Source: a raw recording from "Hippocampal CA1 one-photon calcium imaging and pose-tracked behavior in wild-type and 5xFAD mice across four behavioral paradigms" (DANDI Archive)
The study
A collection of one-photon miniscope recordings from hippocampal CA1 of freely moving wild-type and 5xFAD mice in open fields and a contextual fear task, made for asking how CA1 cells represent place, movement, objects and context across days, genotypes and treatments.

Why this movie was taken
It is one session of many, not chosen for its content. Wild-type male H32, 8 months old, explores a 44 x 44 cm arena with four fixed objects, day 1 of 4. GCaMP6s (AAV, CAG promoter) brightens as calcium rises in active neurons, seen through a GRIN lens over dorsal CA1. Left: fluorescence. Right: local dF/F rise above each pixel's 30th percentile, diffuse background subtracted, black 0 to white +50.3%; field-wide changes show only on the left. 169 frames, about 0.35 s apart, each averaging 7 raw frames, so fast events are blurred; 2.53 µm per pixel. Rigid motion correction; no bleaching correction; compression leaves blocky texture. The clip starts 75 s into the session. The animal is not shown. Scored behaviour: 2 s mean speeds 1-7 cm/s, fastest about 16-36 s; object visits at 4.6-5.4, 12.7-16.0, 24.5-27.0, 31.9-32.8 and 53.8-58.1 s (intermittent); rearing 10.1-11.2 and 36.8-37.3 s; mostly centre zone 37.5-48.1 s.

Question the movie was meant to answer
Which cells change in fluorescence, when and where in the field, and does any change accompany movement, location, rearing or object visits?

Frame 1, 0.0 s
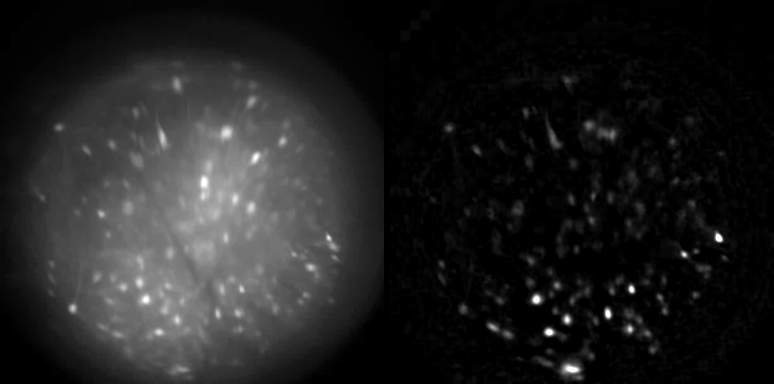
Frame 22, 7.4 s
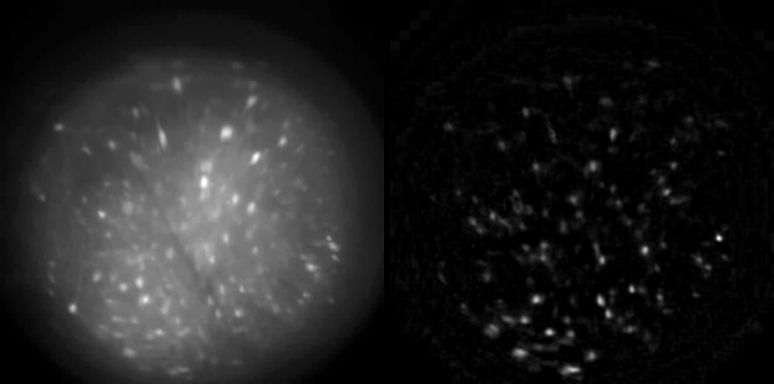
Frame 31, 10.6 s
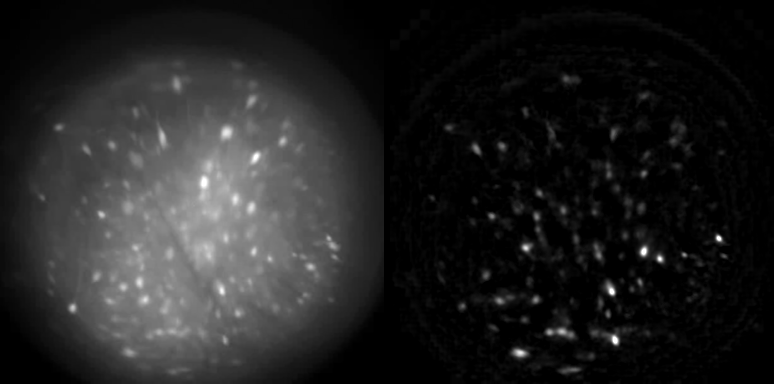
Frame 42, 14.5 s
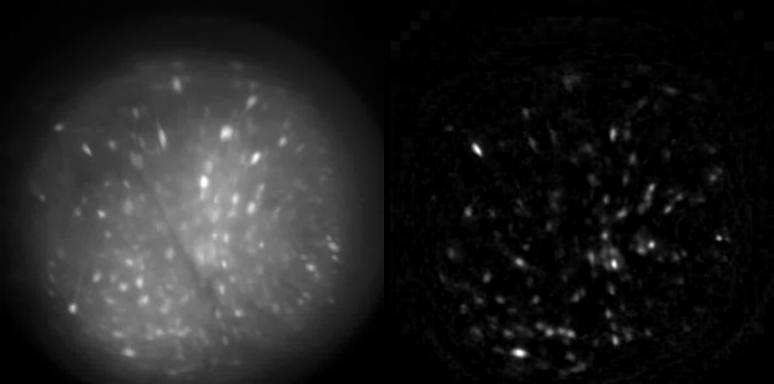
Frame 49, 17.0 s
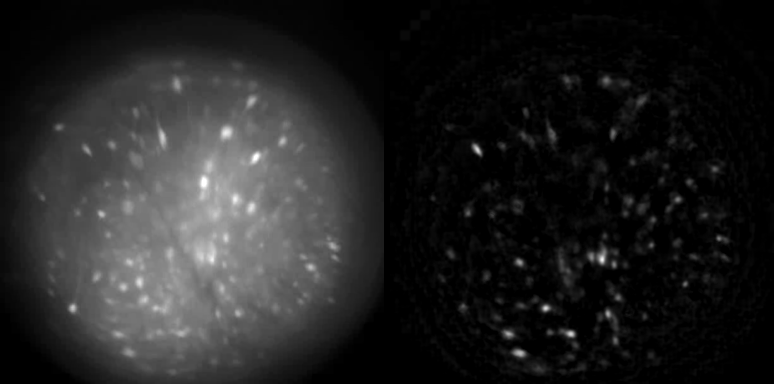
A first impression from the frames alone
Part of the opening ensemble appears to come back together about 57 s later. Frames: at 0.0 s the right-margin cell, its inward partner, a soma at the vessel's lower end and a midline lower-edge signal are all bright. At 57.7 s signals at what look like the same four positions stand out again, in an otherwise quiet field. At 8.5 s the margin pair is strong but the vessel-end soma is weak, so the set can come apart. Other strong opening cells, such as the lower-left ones, do not return. The notes treat the margin pair and the vessel-end cell separately. Known: CA1 place cells sharing a location fire together again on return. Inference: the mouse may have come back to the same wall position, or the cells may form an assembly independent of place. Four cells and about two joint events could also be chance among many active cells.

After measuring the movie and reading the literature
Four early-active hippocampal cells light up again together
Four of about eighteen cells that were bright at the start of a one-minute recording lit up again within half a second of each other 57 seconds later; the mouse was near an object it had visited earlier, but whether place was the cause could not be tested.

The test that would say why these cells return, tracked position over the full session, could not be run, and the coarse substitutes mostly did not support a place account. What follows separates what is seen from what is inferred.

Seen. Several CA1 cells are bright when the clip opens. Four of them, two near the right margin, one at the vessel's lower end and one at the lower edge, rise again at 56.7-57.0 s. Three sit within 0.7 pixel of their opening position; the lower-edge cell is 2.4 pixels off, its opening blob probably includes a neighbour, and it returns at under half strength. Residual motion of 0.1-0.25 pixel cannot do this.

It is a small part of the opening activity. Thirteen of 18 opening cells stay dark, and without the four the match to the opening is 0.03. The vessel cell had already stepped up at 53.9 s, and fired at 13.5 and 15.6 s without the other three; the lower-edge cell fired apart from them at 40 s. Only the margin pair shares both its timed onsets, at 8.1 and 56.7 s. Taken as given, the four-cell coincidence is unlikely (p 0.0006), but they were chosen after looking: among the eight brightest, p runs from 0.010 to 0.19 with the window, and among 18 from 0.02 to 0.58.

Inferred. The mouse visits object 2 at about 5 s and again at 54 and 57 s, so return to a place is the simplest single cause, at about even odds. Against it, all four fire near only one of five object-2 bouts, and after one of eight wall entries. In mouse H26, in the centre zone at the start and again near the end, the opening population does return (0.70, and 0.52 without its eight strongest cells), but this zone match is significant in one of five movies and not in this one (p 0.22). On day 4, with the mouse in a corner, the four sites are silent while other cells are active; drift over days could also explain that. Chance with after-the-fact choice, and an assembly independent of place, remain open.

Averaging over 0.35 s hides the firing order, and a one-minute excerpt shows a single return whose first half began before the clip.

Place cells firing on repeated visits (PMC8775446, opened) and recurring CA1 coactivity (PMC10842170; PMC6971911) are already described. The observation is real, its cause is untested, and nothing new in kind is left.

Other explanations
Chance overlap plus choosing the cells afterwards, about 32%. For: corrected p runs from 0.010 to 0.58 with the cut and window; population match is 0.03 without the four; onset-vector recurrence is below shuffle maxima. Against: p 0.01-0.02 for tight windows among the 8 brightest; large events.

Assembly independent of place, about 13%. For: A and B share both onsets (2 of 2; r 0.94), as does a third ROI at (168,144), about 470 µm from A; 39 ROI pairs coincide at least twice against 24 (14-31) in shuffles, 4 exact pairs against 0-2. Against: C and D fire apart from the others (C 3 of 4 onsets, D 1 of 2), and shared place or behavioural tuning predicts the same excess. Not separable here.

A and B one cell, or an optical copy, about 4%. For: r 0.94, nearly identical onset times. Against: rises about 21/36 at 8 s but 67/36 at 57 s; decay 7.0 versus 3.4 s after the opening (though 5.3 and 5.1 s after the 8 s event); 97 µm apart. It would leave three independent signals.

Motion, focus, display, splice: under 1%.

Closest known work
Nearest, opened (passages): PMC8775446, miniscope CA1 in freely exploring mice; place cells defined by firing again on repeated attendances of a field. Same: re-firing on return in early exploration. Differs: circular track, measured position, many visits; here one return and no coordinates.

PMC10842170 (passages): recurring CA1 pair coactivity, and place firing that is unreliable over seconds. Same: partial recurrence and failed visits. Differs: full sessions over weeks.

PMC6971911 (passages): correlation matrices of repetitive CA1 activity during exploration of a square context, wild type versus mutant. Same: within-session recurrence. Differs: genotype comparison.

Not opened, abstracts only: PMC12517686, CA1 ensembles synchronous within ~25 ms; PMC12933062, no topography of place cells.

Left as new: nothing in kind; only the example.

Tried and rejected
Onset-vector recurrence: best match 7.8 versus 56.0 s (r 0.72) is below the surrogate maximum (mean 0.83), not significant. Whole-population return in this movie: vanishes without the four. Zone-matched similarity across five movies: significant in 1 of 5. Object-2 or wall-entry trigger for the group: 1 of 5 bouts, 1 of 8 entries. C as an object-2 cell: p 0.010, best of 100, not kept. Edge motion: too small. Right-panel saturation: amplitudes taken from the left panel.

Processing: 7-frame averaging (0.35 s) can make onsets up to about 0.35 s apart look simultaneous and hides firing order, but cannot create isolated rises at four sites. Excerpting matters more: one minute of ten cuts off the opening onsets and yields one return. One-photon out-of-focus light may mix neighbours, chiefly at D. The 30th-percentile baseline affects only the right panel; the left panel agrees.

